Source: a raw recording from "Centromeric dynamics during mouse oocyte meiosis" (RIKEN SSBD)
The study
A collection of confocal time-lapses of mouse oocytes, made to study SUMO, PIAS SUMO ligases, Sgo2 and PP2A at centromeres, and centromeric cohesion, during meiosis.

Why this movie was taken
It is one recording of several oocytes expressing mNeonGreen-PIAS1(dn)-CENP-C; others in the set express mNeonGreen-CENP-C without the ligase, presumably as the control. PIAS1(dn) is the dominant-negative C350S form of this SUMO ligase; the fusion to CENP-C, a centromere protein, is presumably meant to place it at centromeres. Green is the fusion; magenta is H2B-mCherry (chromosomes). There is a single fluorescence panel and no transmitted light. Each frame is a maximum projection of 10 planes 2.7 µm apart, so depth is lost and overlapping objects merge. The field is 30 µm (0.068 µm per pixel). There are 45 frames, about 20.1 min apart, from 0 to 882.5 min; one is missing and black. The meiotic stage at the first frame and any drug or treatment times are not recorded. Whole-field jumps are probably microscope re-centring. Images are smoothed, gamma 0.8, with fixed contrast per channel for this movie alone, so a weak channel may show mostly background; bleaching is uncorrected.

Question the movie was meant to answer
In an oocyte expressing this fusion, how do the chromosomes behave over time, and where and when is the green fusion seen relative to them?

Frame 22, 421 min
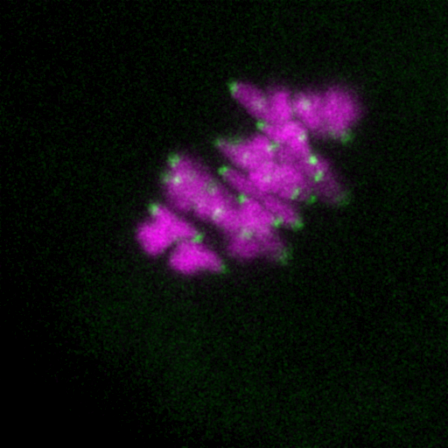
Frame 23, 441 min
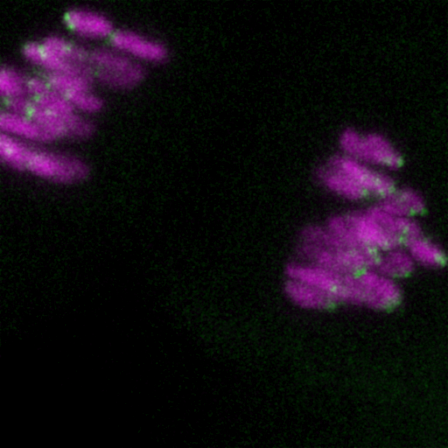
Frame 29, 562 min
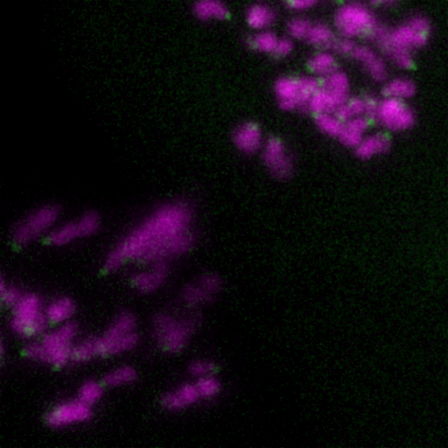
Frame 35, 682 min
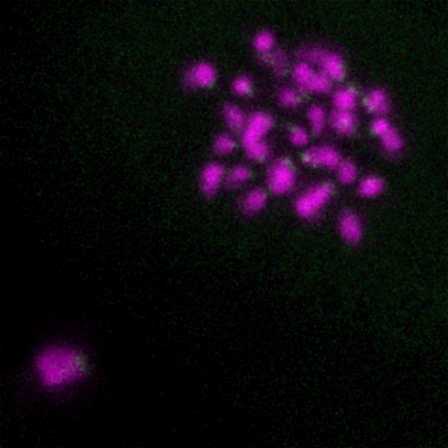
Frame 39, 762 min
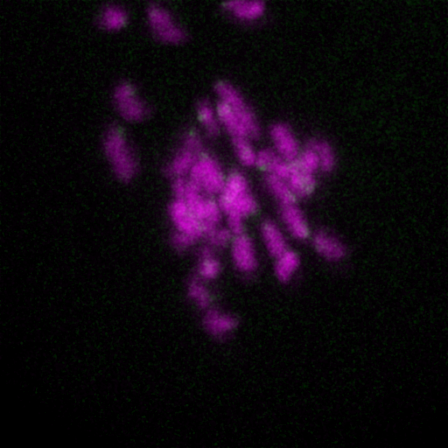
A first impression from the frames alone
Focus dimming and side-by-side small bodies suggest sisters part after, not during, anaphase I. Seen: double foci sit on single chromosomes at 441-461 min. Foci dim abruptly by about 521 min. Later, small neighbouring bodies appear in twos at the edge of the set (for example 562, 642 and 702 min), several with a single focus, and more than 20 bodies are distinguishable in one set. Inference: a double centromere splitting in two would lower signal per focus and raise body number together, and recently parted sisters might stay near each other. Fusion loss, depth and two-lobed dyads are alternatives.

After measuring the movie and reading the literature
Some sister chromosomes come apart after first division
In two of four mouse eggs carrying a blocked SUMO enzyme at their centromeres, more small chromosome pieces than the normal 20 were counted after the first meiotic division, as if some joined pairs had come apart, but the dimming of the green spots at that time is no evidence for it because control eggs lose green at the same stage.

After the first meiotic division a mouse egg should keep 20 chromosomes, each of two sister chromatids joined at the centromere. This egg expresses dominant-negative PIAS1 tethered to centromeres through CENP-C. The first reader proposed that sisters part after anaphase I, because foci dim at about 521 min and small neighbouring bodies appear later.

The dimming argument fails. Between 501 and 521 min green leaves the whole chromatin (65 to 26 units), while background-corrected foci keep their median strength (2776 to 2762) and number (58 to 57); their sum falls 25%. All six movies opened lose chromatin green on leaving telophase, both controls included. In control L7, whose dyads stay joined, the median focus drops from 5239 to 3026. Conservation of total signal cannot be tested, because the sets are cut by the field edge.

The body argument holds in part. Lone anaphase chromosomes carry double foci, as joined sisters should, and at 562 min small neighbours carry one each. I counted about 30 bodies by eye at 682 min. A counter restricted to the egg set gives 23-26 at 622-702 min over nine settings, against 18-21 both in this egg's metaphase I and in late control L7, and the bodies are smaller. The excess appears in two of four PIAS1(dn) eggs, this one and L23 early on. L22 and L16 do not count above the control, although small separate bodies are visible in both. The counter misjudged known metaphase I sets by a few bodies, and only one control has usable late frames.

What is seen is more, smaller bodies than in one control, some with a single focus. Untested are sisterhood, loss of cohesin and the ligase as cause. The maximum projection, smoothing and 20 min interval could merge bodies and lower counts, or make two-lobed dyads look like two bodies; they could also hide separation within the telophase mass. Close focus pairing falls by 562 min but is also low in a pre-anaphase control. I therefore put some separation in this egg at 0.75, and mainly post-anaphase timing at 0.6.

The idea is not new. The record has no text, but reference lists point to Ding et al. 2018, whose title says the post-anaphase SUMO pathway maintains centromeric cohesion through the meiosis I-II transition. The nearest paper I opened, PMC12436617, states that PIAS is required for pericentromeric cohesin maintenance after anaphase I. I did not read Ding 2018, so I cannot say what its figures plot. Nothing established here goes beyond it.

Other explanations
(a) Dimming is the general release of green from chromatin as telophase ends: favoured, about 0.9. For: chromatin-wide green falls 65 to 26 (main), 147 to 37 (L16), 142 to 49 to 22 (L22), 242 to 48 (control L18), 308 to 41 across missing frames (control L7), 183 to 48 (L23, median measure). In control L7 the median focus also falls, 5239 to 3026, with 32 to 34 foci and dyads intact later. Against: summed foci also fall in main (25%) and L22 (1829 to 643, number 59 to 22), so loss or detection limits act on foci too.
(b) Unloading, bleaching or focus depth: about 0.6 as contributor. Main median focus falls from 2762 to 1600 between 521 and 762 min. It cannot raise body number.
(c) Two-lobed intact dyads, projection overlap or segmentation error: about 0.25 as a full explanation. For: modest excess, counter error in known cases, finer segmentation splits control dyads (main 35: 35; L7 29-34). Against: smaller isolated single-focus bodies; excess holds in 9 of 9 settings at frames 32-36.
(d) Sisters parting in anaphase I itself: about 0.2. Against: double foci on the few resolvable chromosomes; most are hidden.
(e) Polar-body chromosomes mixed in or extra chromosomes retained by the egg: about 0.1. The second set is distinct at frame 35, but the field was recentred and the set followed after frame 37 could not be verified.

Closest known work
Nearest opened: PMC12436617 (passages read): attributes to Ding 2018 the need for SUMO/PIAS in cohesin maintenance after anaphase I, and reports single chromatids when cyclin B1 inhibition of separase is lost; same outcome, different manipulation. Ding et al. 2018 Curr Biol (not opened, no PMC id found; probable source): same system and same conclusion by title. PMC5454377 (abstract only): premature sister separation in meiosis II in aged mouse oocytes; different trigger. PMC4536785 (abstract only): Arabidopsis pans1 loses centromere cohesion in interkinesis; same timing, other organism. PMC9194678 (opened): SUMO near oocyte pericentromeres; localisation only. PMC8013787 (opened): no SUMO passage found. Left as new: nothing established; only the unproved side-by-side detail.

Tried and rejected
Unfiltered counts included polar-body and edge objects and were replaced by the filtered sweep, which lowered the main count from 26-30 to 23-26 and removed the apparent excess in L22. Finer segmentation splits bivalents (44-47 for 20) and control dyads, so it and its foci-per-body tables were not used. Focus-pair fractions depend on threshold and crowding, and a pre-anaphase control reads low. Summed focus signal is confounded by cut sets. The noise estimate in a check returned inf and was replaced by a ring-based one. My earlier statements that L16 loses chromatin green more weakly, and that 4 of 4 movies repeat the excess, were wrong and are corrected.

